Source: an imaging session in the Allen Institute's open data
# Two waves after the first lick: motor cortex in a brain-computer task that needed little control

A mouse whose water spout was driven by one neuron in its motor cortex brought that spout to its mouth on 140 of 147 trials. That looks like mastery. Yet the neuron was close to its quietest while the spout travelled, and its activity from before the task began would have worked almost as well. Its main response came when the journey was all but over and the mouse started to lick.

Its neighbours were organised around the same moment. Ten of the 31 recorded cells switched on together at the first lick. Nine more followed about a second later. The second group looks at first like a response to water, but its timing followed the start of licking. Much of the first group was also recruited when the spout moved away, and the cells already had their partners before the first trial. The session therefore says little about learned control and a good deal about how a small patch of cortex divides up a single drink.

## The circuit and the task

The cells lay 150 µm below the surface of primary motor cortex, in upper layer 2/3. This layer is known to combine input from sensory cortex, other motor areas and the thalamus, and to excite the deeper neurons that send commands out of cortex. Two-photon imaging followed the cells 58 times a second, for 104 s before the task and 29 minutes during it. Brightness is taken here as a measure of calcium, and so indirectly of firing. Changes are given as a percentage of each cell's resting level, the slowly moving floor of its fluorescence.

The mouse was a 12-week-old male, three days into water restriction and so probably new to the task. It carried the gene-editing enzyme Cas9, but the records name no edited gene, no indicator and no cell type. The experimenter picked the cells. Most fluctuated continuously by a few tens of percent, with few large isolated spikes of calcium. That would fit steadily firing cells such as inhibitory interneurons, but it would also fit ordinary signals diluted by background light.

Each trial began with a tone. Whenever one chosen cell, the conditioned neuron, was brighter than a threshold, the spout advanced at a speed proportional to the excess. It had 10 s to cover 7 mm, and a lick within 2 s of its arrival released water. At least 3 s later, once the cell had been briefly quiet, the spout withdrew, and the next tone followed in 0.75 s. The mouse made no contact with the spout on the first four trials, despite some free drops, and went on to collect 131 rewards. It typically began licking 0.45 s before the water came, at about six licks a second.

In published work on this task, the conditioned neuron increases its activity over tens of trials, more than its neighbours do. It moves the spout in brief bursts, mostly in the last second before reward (Daie and colleagues, 2026, preprint). This session went differently.

## The conditioned neuron moved the spout with its resting glow

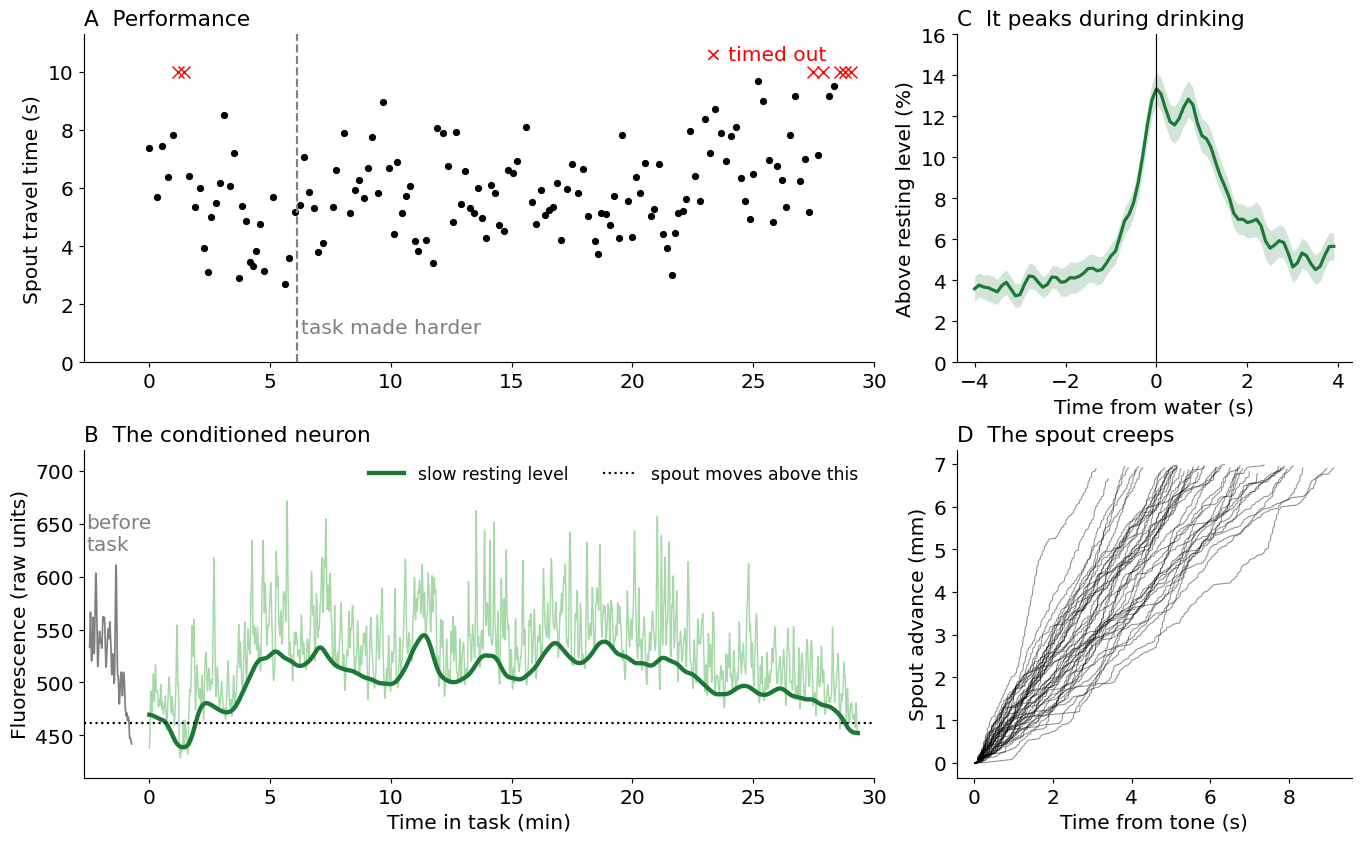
The conditioned neuron was above threshold in 75% of all imaging frames, because for most of the session the threshold lay below its resting level (panel B). The spout accordingly crept forward at a nearly steady pace and took a median of 5.7 s to arrive (D). The last second accounted for 20% of the distance, close to the 17% expected at constant speed.

The cell's activity was poorly timed for the job. It stood about 4% above rest while the spout travelled, before licking began, and 11.7% above rest in the 1.5 s after the water, when it could no longer help (C; shading in all figures is the standard error). It was more active during drinking than during travel on 86% of rewarded trials. Its activity in the last second before water did not grow across the session (correlation with trial number, 0.01).

Replaying the cell's signal through the spout's rule shows how little timing mattered. With the true trial starts, the replay gave 141 arrivals, one more than really occurred. With starts moved at random by up to 30 s, it gave 143 (95% range, 140 to 146). The resting level plus measurement noise, with every burst removed, still gave 131, although more slowly. The noise helped, since downward flickers never pulled the spout back, and the resting level alone gave only 69. Activity recorded before the task succeeded from 87% of starting points, even at the harder of the session's two settings.

The likely consequence is that the circuit had little to learn from. Extra activity could bring the water sooner, but it came almost regardless of what the cell did after the tone.

## A slow brightening looked like learning

Performance did improve at first. Median travel time fell from 6.9 s in the first ten trials to 3.7 s in trials 20 to 29 (A). The experimenter then cut the spout's speed for a given brightness by a third. Travel time settled near 5.6 s and lengthened again in the last seven minutes, and five of the final ten trials timed out.

These changes tracked the conditioned neuron's resting level. The cell brightened by 12% during the early improvement, and the whole gain was in its floor, with nothing added in bursts. At the harder setting, a higher floor meant a faster trial (rank correlation with travel time, −0.65).

One observation favours real conditioning. Between the first ten trials and the long middle of the session, this cell brightened more than all but one of the other 30, while the typical neighbour did not change. A sustained rise in firing would be a valid solution to the task. Against this, the cell had been just as bright before any reward was on offer. It averaged 542 raw units in the first minute of the pre-task recording and sagged to about 470 by the end of it. It stayed at 475 in the opening trials and then came back to 535. It rose no further when the task became harder. Recovery from a dip is the simpler reading. The closing failures coincided with a general fading: the conditioned neuron lost 8% and its typical neighbour 7%, as the tissue slid slowly under the microscope.

## Licking sets off two waves

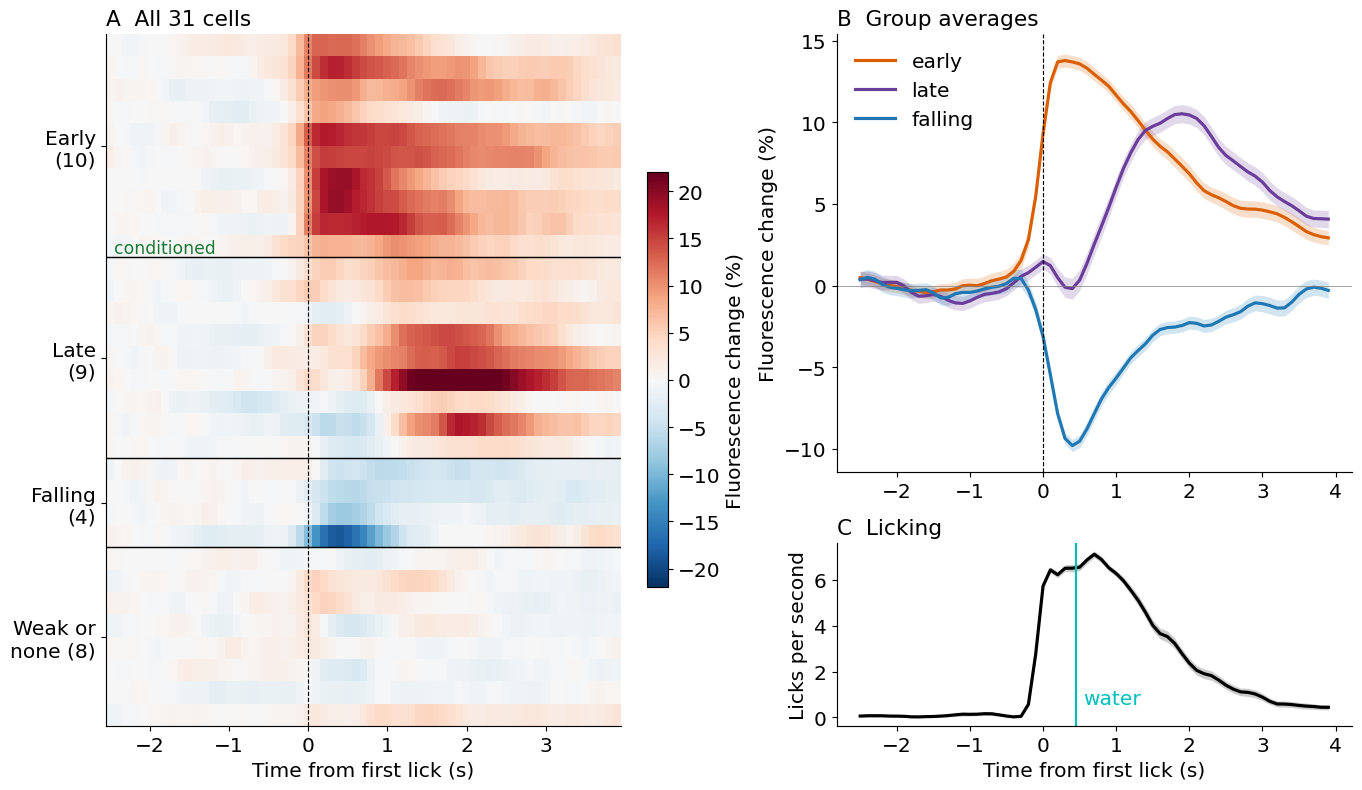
Of the 31 cells, 28 changed their activity around drinking more than they did at randomly shifted times. In 23 the change reached at least 5%, and these fell into three groups.

Ten early cells, the conditioned neuron among them, rose almost as one. All reached half of their peak between 60 ms before and 20 ms after the tongue first touched the spout, give or take 40 ms, and their median peak was 16%. Because calcium signals lag firing, these cells probably began to fire as the jaw opened and the tongue set out. No cell showed a reliable build-up 0.4 to 1 s before contact, although the spout had been approaching for seconds.

Nine late cells climbed through half of their peak 0.5 to 1.4 s after the first lick, with a median of 0.8 s. Their median peak was 8%, but the strongest reached 25%, the largest response in the field. As a group they crested at about 2 s, when licking was dying away. The division is not absolute: two of the nine also jumped by more than half of their peak at the first lick, and some early cells stayed high through both waves.

Four falling cells dimmed as licking began, by a median of 8% and in one case by 19%. The order of the 23 cells was highly repeatable, with a rank correlation of 0.92 between odd and even trials.

The tight start of the early wave suggests a common input, such as a copy of the command to lick or the first sensation of moving the mouth. The falling cells may be inhibited by the same event. The late wave is far too slow to be a simple synaptic relay of the early one. It may reflect a second input or a second phase of the behaviour. Calcium building up lick by lick could contribute, but alone would reach half of its peak sooner, at about 0.6 s.

## The late wave keeps time with licking onset, not with water

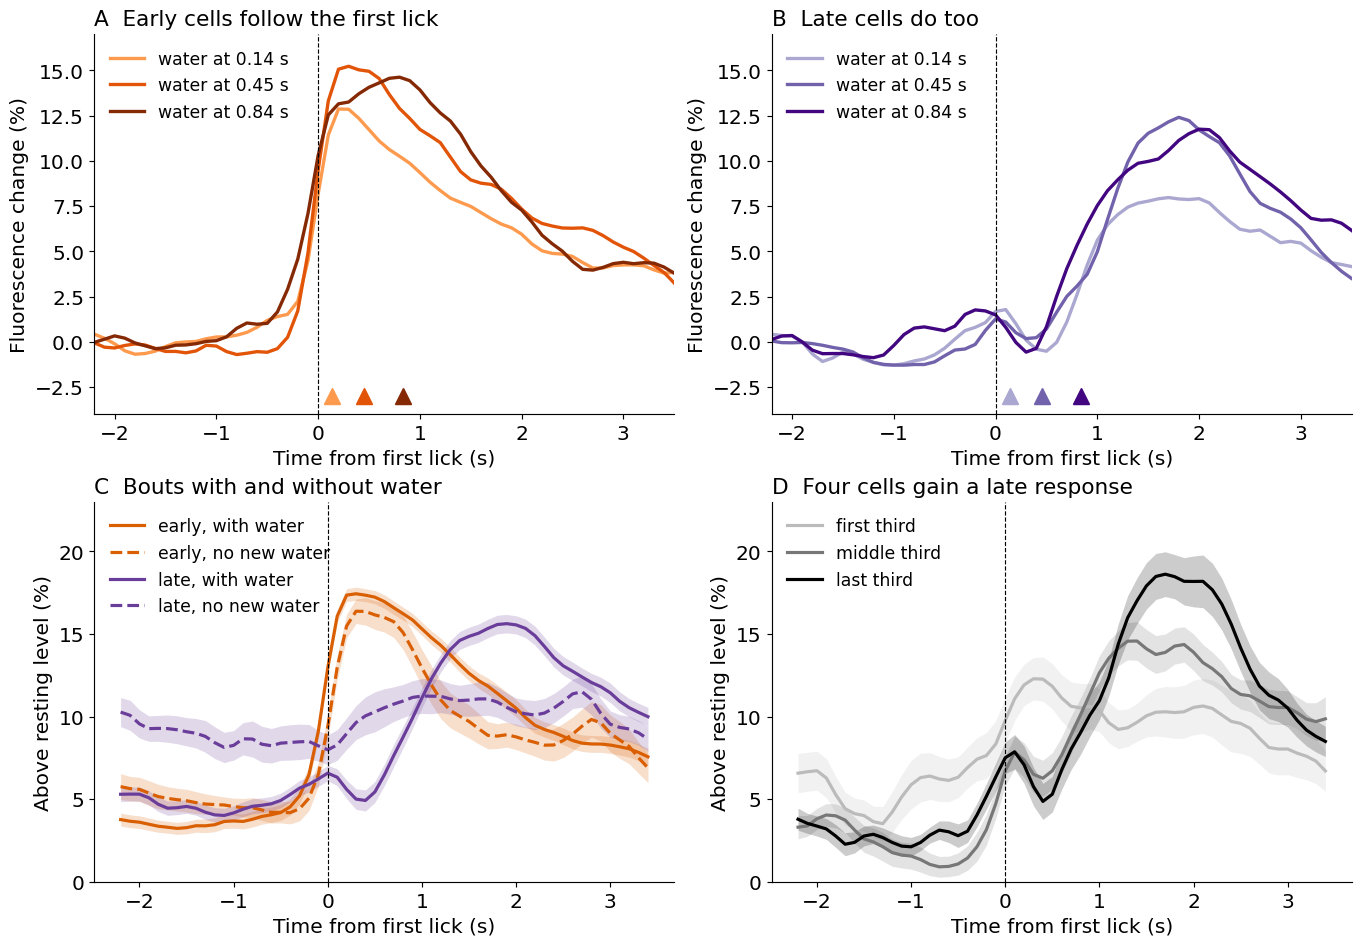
The mouse sometimes began licking well before the spout had arrived and sometimes only as it stopped, which separates the first lick from the water. In the three thirds of trials sorted in this way, water came 0.14, 0.45 and 0.84 s after the first lick (triangles in panels A and B). The early cells rose at the same moment in all three, as expected.

So, unexpectedly, did the late cells. Their average reached half of its peak at 0.90, 1.08 and 0.86 s. A response triggered by water should have slipped by 0.7 s. Across trials, the wave moved by −0.1 s for each second that water was delayed (95% interval, −0.3 to 0.2). On the 14 trials in which water took more than a second to come, the late cells had already risen by 13% before it did. Nor did the wave mark the end of licking. Its rise moved by only 0.1 s for each extra second that the mouse kept drinking (−0.1 to 0.2), and its crest by about 0.3 s.

The two waves parted company in 43 bouts of licking that brought no new water (C). The early cells responded with three quarters of their usual strength, 10% against 13%, and the pattern across all cells at lick onset was nearly the same (correlation 0.89). The late cells rose by only 2%, against 11% in rewarded bouts. But the dry bouts were shorter, four licks against twelve, and they usually came a few seconds after a drink, when the late cells were still partly active. The seven dry bouts of seven licks or more raised the late cells by 6.5%, and the shorter ones hardly at all. The longest, 18 licks on a trial that timed out, drew a full wave of 16%. The late wave therefore seems to need sustained licking rather than water.

One guess is that the first lick launches a stereotyped sequence, and that the late cells belong to a later step in it, such as a shift of posture or of the jaw. Another is that they are held down at the start of licking and then released. Several dipped before they rose, although most of those dips emerged only as the session went on and could come from brain motion. Reward responses are known in both excitatory and inhibitory neurons of mouse motor cortex (Lee and colleagues, 2022). These cells show that activity which follows a reward need not be timed by it.

## A few cells gained late activity

The early cells' average response was 12.9%, 13.8% and 12.9% in successive thirds of the session, although single cells rose or fell. The late cells' response rose from 7.1% to 10.3% to 12.8%. Part of that rise came from quick early trials, in which activity left over from the trial's start raised the baseline. In trials longer than 5 s the growth was smaller, from 8.5% to 12.5%. Nor was it shared by the whole group. Three late cells carried most of it, while the other six together stood 17% above rest in the first third and 18% in the last. The strongest late cell barely changed, and one went the opposite way, from 13% to 6%.

Panel D shows the four clearest gainers: those three, and an early cell that acquired a second peak, going from 9% to 23%. Between 1 and 2 s after water the four stood 9% above rest in the first third and 19% in the last. The growth was not steady from the outset, since the first four rewards of the day drew large late responses of 14 to 21%.

Over the same period, licks in the 3 s after water fell from 11.3 to 8.7, but bout length did not account for the growth. Tissue movement is a harder rival. Bouts that measurably shifted the image became more common, and three of the four cells dimmed over the session, one by enough to explain most of its percentage gain. The fourth barely dimmed and grew the most, however, and across all cells growth was unrelated to dimming (correlation 0.04). If neural, the change could reflect practice at drinking, waning thirst or strengthened input to a few cells. It came after the water, so it cannot have helped to move the spout.

## The departing spout recruits much of the early group

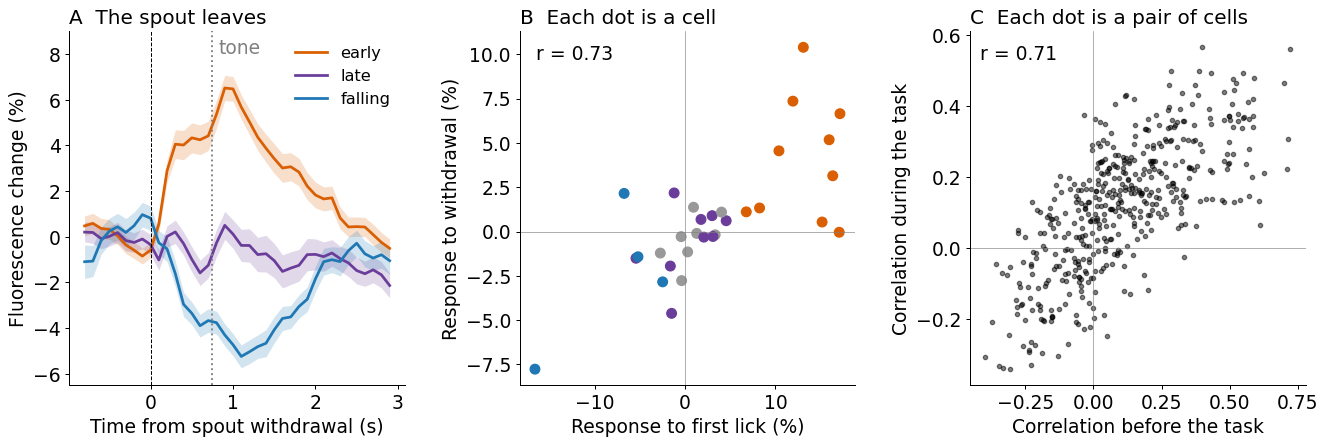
Most early cells were not simply reporting the tongue on the spout. On 94 trials the spout withdrew with no lick detected near that moment. Six of the ten early cells nevertheless rose, by 3 to 10%, reaching half of that rise in about 0.15 s. A second, smaller step came with the tone, as the spout set off again (panel A shows the whole group). The late cells as a group did not respond, and the falling cells on average dipped again.

Across all 31 cells, the response to withdrawal resembled a weaker copy of the response to the first lick (correlation 0.73; B). The exceptions matter. Two of the strongest early cells, which rose by 15 and 17% at the first lick, did not respond to withdrawal at all, and the conditioned neuron barely did. The early wave therefore seems to contain two kinds of cell: some tied more closely to licking, and others engaged by several abrupt events.

The broadly engaged cells were already responding on the first four withdrawals, before the mouse had touched the spout that day. They may report a twitch of the face or forelimbs, the sound and touch of the moving spout, or a jolt of arousal. Licks into empty air would have gone undetected and are also possible. Movement-related activity is known to be widespread in the mouse brain and especially strong in motor regions (Wang and colleagues, 2025), which makes a shared movement the most likely cause.

## The partnerships were there before the task

Cells that fluctuated together before the task did so during it. Across 465 pairs, the correlation beforehand predicted the correlation in the task at 0.71 (C), even with the average responses to licks, water and withdrawal removed. Shuffling the cells' identities never gave more than 0.26. The match loosened only modestly, from 0.75 in the first third of the session to 0.64 in the last.

This was more structured than a common brightening of the whole field. Pre-task correlations averaged only 0.10 but ranged from −0.40 to 0.72. Cells that would later form the early wave were already correlated at 0.33 with each other, against 0.18 with the future late cells and −0.06 with the future falling cells. The strongest shared pattern before the task carried 23% of the variance and resembled the later response to the first lick (correlation 0.64), and the late response about as closely. Much of it came from two episodes, 12 s in all, that may have been bouts of movement. Without them the early cells' mutual correlation fell to 0.15, but the match across all pairs remained 0.67.

Stable shared inputs or local connections may define these groups, which the task then called on much as it found them. Similar movements of the mouse, and of its brain, in both periods could also produce the match. Most activity remained unexplained by the task: its events predicted less than a tenth of the typical cell's variance in held-out data, and about 20% for early cells.

## How far the picture can be trusted

The main worry is that licking moves the brain. The image shifted by roughly 3 µm during a bout and drifted by roughly 8 µm over the session. Removing everything that covaried with measured motion took away 20 to 60% of a wave, depending on the delay allowed, but that also removes real activity that accompanies movement. The early wave was the same size in bouts with no detectable shift as in bouts with one, about 14% in both. The late wave persisted without a shift but was smaller (7% against 12%), as were the dips (6% against 9%), although most such bouts came early in the session. The early wave is therefore the most secure, and motion may inflate the other two responses. Flicker at the rhythm of the tongue was only about 1%.

Motion was measured only once a second and in steps about as large as the shift itself, and light from surrounding fibres was not subtracted. Opposite signs and different timings in neighbouring cells rule out a single background signal as the whole explanation, but not as a contribution. No pupil or body measurements were available, so arousal and unseen movement remain open. All fractions describe 31 hand-picked cells in one mouse on one day.

